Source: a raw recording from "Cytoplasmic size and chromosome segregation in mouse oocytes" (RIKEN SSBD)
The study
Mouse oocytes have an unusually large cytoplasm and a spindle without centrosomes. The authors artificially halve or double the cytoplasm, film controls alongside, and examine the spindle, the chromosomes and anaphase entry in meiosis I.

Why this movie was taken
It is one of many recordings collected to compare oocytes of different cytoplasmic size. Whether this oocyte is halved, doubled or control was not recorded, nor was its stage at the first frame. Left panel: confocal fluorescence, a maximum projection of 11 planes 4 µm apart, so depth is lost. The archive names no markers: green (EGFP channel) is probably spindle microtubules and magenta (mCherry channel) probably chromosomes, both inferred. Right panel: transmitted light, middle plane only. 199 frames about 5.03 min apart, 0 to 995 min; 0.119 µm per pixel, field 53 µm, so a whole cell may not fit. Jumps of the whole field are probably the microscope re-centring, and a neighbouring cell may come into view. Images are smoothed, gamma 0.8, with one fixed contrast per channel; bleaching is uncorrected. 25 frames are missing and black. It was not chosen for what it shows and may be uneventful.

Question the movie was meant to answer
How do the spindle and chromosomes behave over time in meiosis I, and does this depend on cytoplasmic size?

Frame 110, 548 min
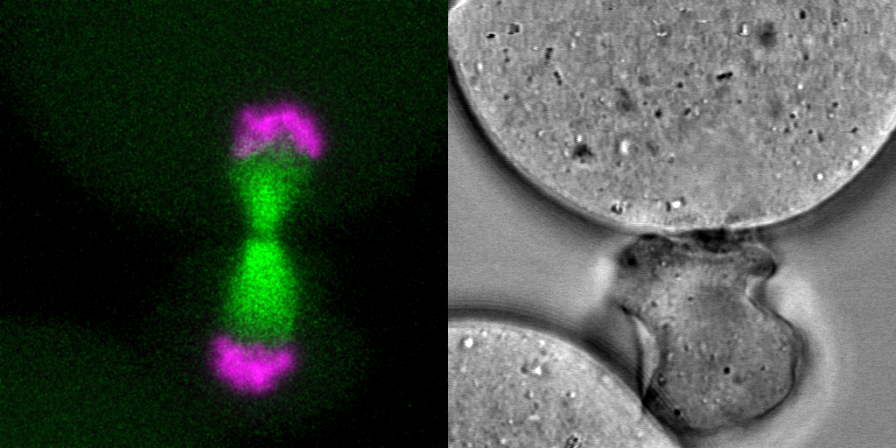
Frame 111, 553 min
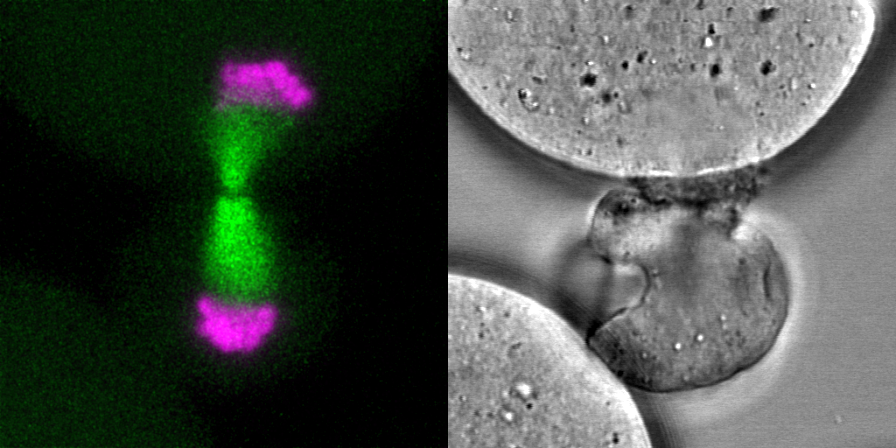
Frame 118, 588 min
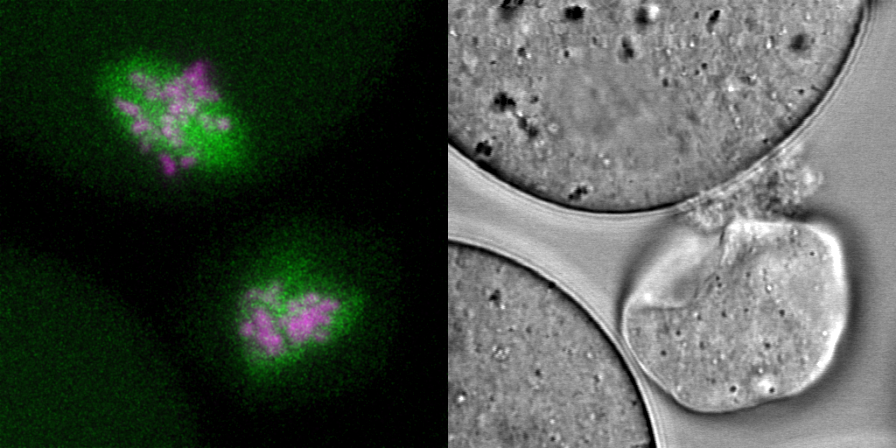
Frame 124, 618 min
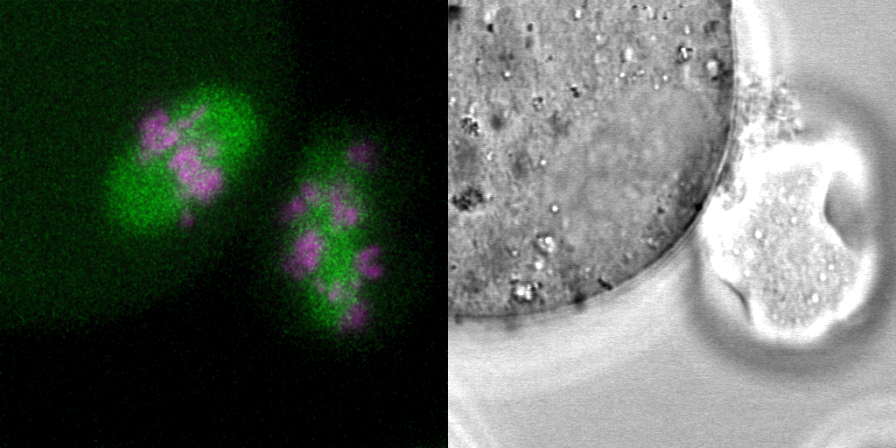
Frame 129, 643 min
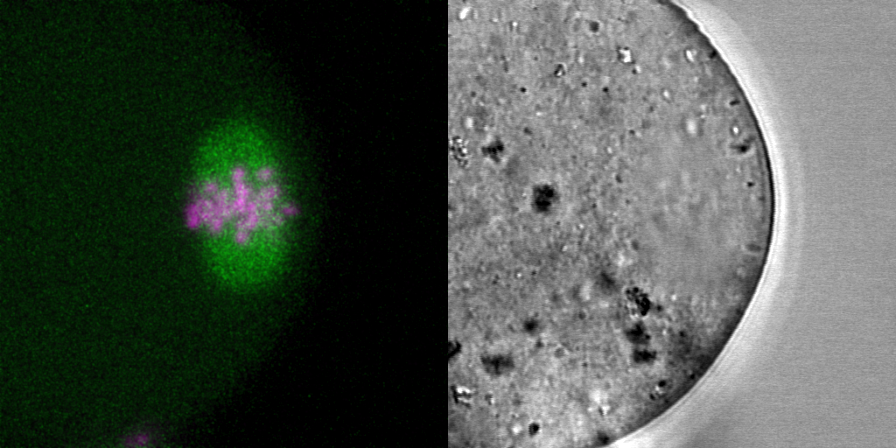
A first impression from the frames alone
Polar body builds a second microtubule array but does not form a plate. Frames: after the bridge disappears, chromosomes loosen and microtubules surround them in both cells. The oocyte has a tight plate by 613 min; the polar body's chromosomes are clumped at 588-593 min and spread along an array about 25 µm long at 618 min, still dispersed at 633 min. Its layout resembles the oocyte's own meiosis I array at 80 min, elongated with chromosomes along its whole length. Inference: the polar body may follow a slow, poorly aligned route because it lacks pole organisers or spindle factors, or may be starting a disordered segregation. It then leaves view, so a late plate is possible.

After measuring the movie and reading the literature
Polar bodies rebuild microtubules without lining up chromosomes
In three of three mouse eggs whose polar body (the small cell cast off at division) persisted, the polar body rebuilt microtubules around its chromosomes but was not seen to line them up, over 50 minutes to 7.5 hours, while the egg beside it did; why is untested.

What is missing first: the claim that the polar body cannot align its chromosomes needs long 3D tracking of many polar bodies and markers for poles, kinetochores, cell-cycle state and death. None can be run on these projected, two-channel movies. One test that could be run, measuring every usable frame in the longer movies, was run, and it weakens one of the two repeats.

When a mouse oocyte divides, its chromosomes are shared between a large and a small cell. In the main movie both start alike: the bridge is gone at frame 116, and within about ten minutes both sets loosen and microtubules surround them. Then they part. The oocyte's spread falls to 1.9-2.0 µm about 35 min after bridge loss; the polar body's rises from 1.9 to 4.6-4.8 and then 6.0 µm. At frame 117 the two do not differ. The polar body array, 17-20 µm long, nearly fills a 25 µm cell.

Across the dataset, 3 of 3 persistent polar bodies show no held plate. L10 over 7.5 h has 1 plate-like frame of 70, still a compact telophase mass, against 17 of 70 for its oocyte. L27 over 4.1 h has 0 of 36 against 15 of 36. Against this reading, the L27 polar body entered scattered, compacted with time, and ended with overall spread close to its oocyte's. L27 is therefore a weak repeat and slow alignment is possible there. In L28, 1 of 1, a polar body that slipped back joined the oocyte's array and the combined set made a plate after about three hours; a second spindle was present, so this does not name the cause.

Could the processing make it? Frames are maximum projections of planes 4 µm apart, smoothed. Projection can make a plate seen face on look scattered. In main this fails: summed signal is equal in both cells, and spread up to 4.6-6.0 µm exceeds any width of the oocyte's plate (2.9-3.2 µm). For L27 the numbers alone do not exclude it. No averaging was applied; black frames hide some minutes.

The best account, about 60%, is that the polar body's surroundings permit microtubules but not alignment. Delay is a serious rival for main, degeneration for L10. The reader's causes are untested.

The record and abstract do not mention it; the paper could not be read. The nearest opened paper says mouse first polar bodies are mostly apoptotic, so poor alignment is unsurprising. What is left is the timing against the sister oocyte, in three polar bodies.

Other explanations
1. Delay only: the main polar body would have plated later. For: about 50 min seen; L28 took about 175 min; L27 compacts with time. Against: no held plate in L27 (4.1 h) or L10 (7.5 h). About 30% for main.
2. Early degeneration or light damage. For: mouse first polar bodies described as mostly naturally apoptotic; L10 ends with ragged clumps. Against: in main, separate chromosomes and a fresh array. No death marker, so not testable. About 20% as main cause in main, higher in L10.
3. Abortive segregation or second division. For: L10 DNA in two clumps by frame 114; widening SD in main. Against: in main chromosomes lie along the whole array, not in two groups; no furrow seen. Sister separation not testable. About 15%, can co-occur.
4. Defect carried from anaphase. For: L27. Against: main and L10 sets were compact. About 10% for main.
5. Projection artefact making a real plate look spread. Against: see full report. Under 5% for main; not excluded for L27 on numbers alone.
Rivals overlap, so figures need not add to 100.

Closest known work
Nearest opened: PMC10167372 (passages) states that most mouse first polar bodies are naturally apoptotic. Same cell; no spindle or alignment measurement in the passages read. Left as new relative to it: live timing of microtubule reassembly and chromosome spread in the polar body against its sister oocyte.
PMC7253481 (passages): MII cytoplasm with upregulated Prc1 supports spindle bipolarization; bears on what ooplasm supplies, not on polar bodies.
PMC12457643 (passages): same laboratory's EGFP-Map4 and H2B-mCherry, consistent with the marker guess.
PMC12436617 (passages): meiosis timing and sister separation, oocyte only.
PMC4728387 (abstract only): cytoplasm sets MII spindle size, not polar bodies.
PMC3179692, PMC3969274 (opened, searched terms absent). PMC8789866 (opened): not about this.
PMC8027822, PMC5539348 (polar body transfer): could not be opened.
From memory, untested: Wakayama and Yanagimachi 1998; Wang 2014; older descriptions of disordered chromosomes in mouse first polar bodies.

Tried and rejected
- Lost chromosomes or focus: rejected for main by summed signal.
- SD/length alone as plate test: oocyte ratio also rises to 0.30-0.35 when its spindle is seen end on (L10), so most oocyte frames there fail it too (17 of 70 pass). A failing frame is weak evidence; the contrast is in zero or one passing frames over a long time.
- Shape alone: does not separate polar body from oocyte at the end of L27.
- Main frame 126 (cells merged), 128 (partial), 121 and 125 (black): not used.
- Outline by weak green failed at most thresholds where cells touch.
- Reabsorption in main: not supported; oocyte chromosome area 64-75 µm² at frames 129-133 against 72-75 at 123-124.
- A check returned nothing; rerun as a check.
- Corrected from my first version: 'never' became 'not seen to', the L10 claim had rested on sampled frames, and the explanation dropped from 75% to 60%.

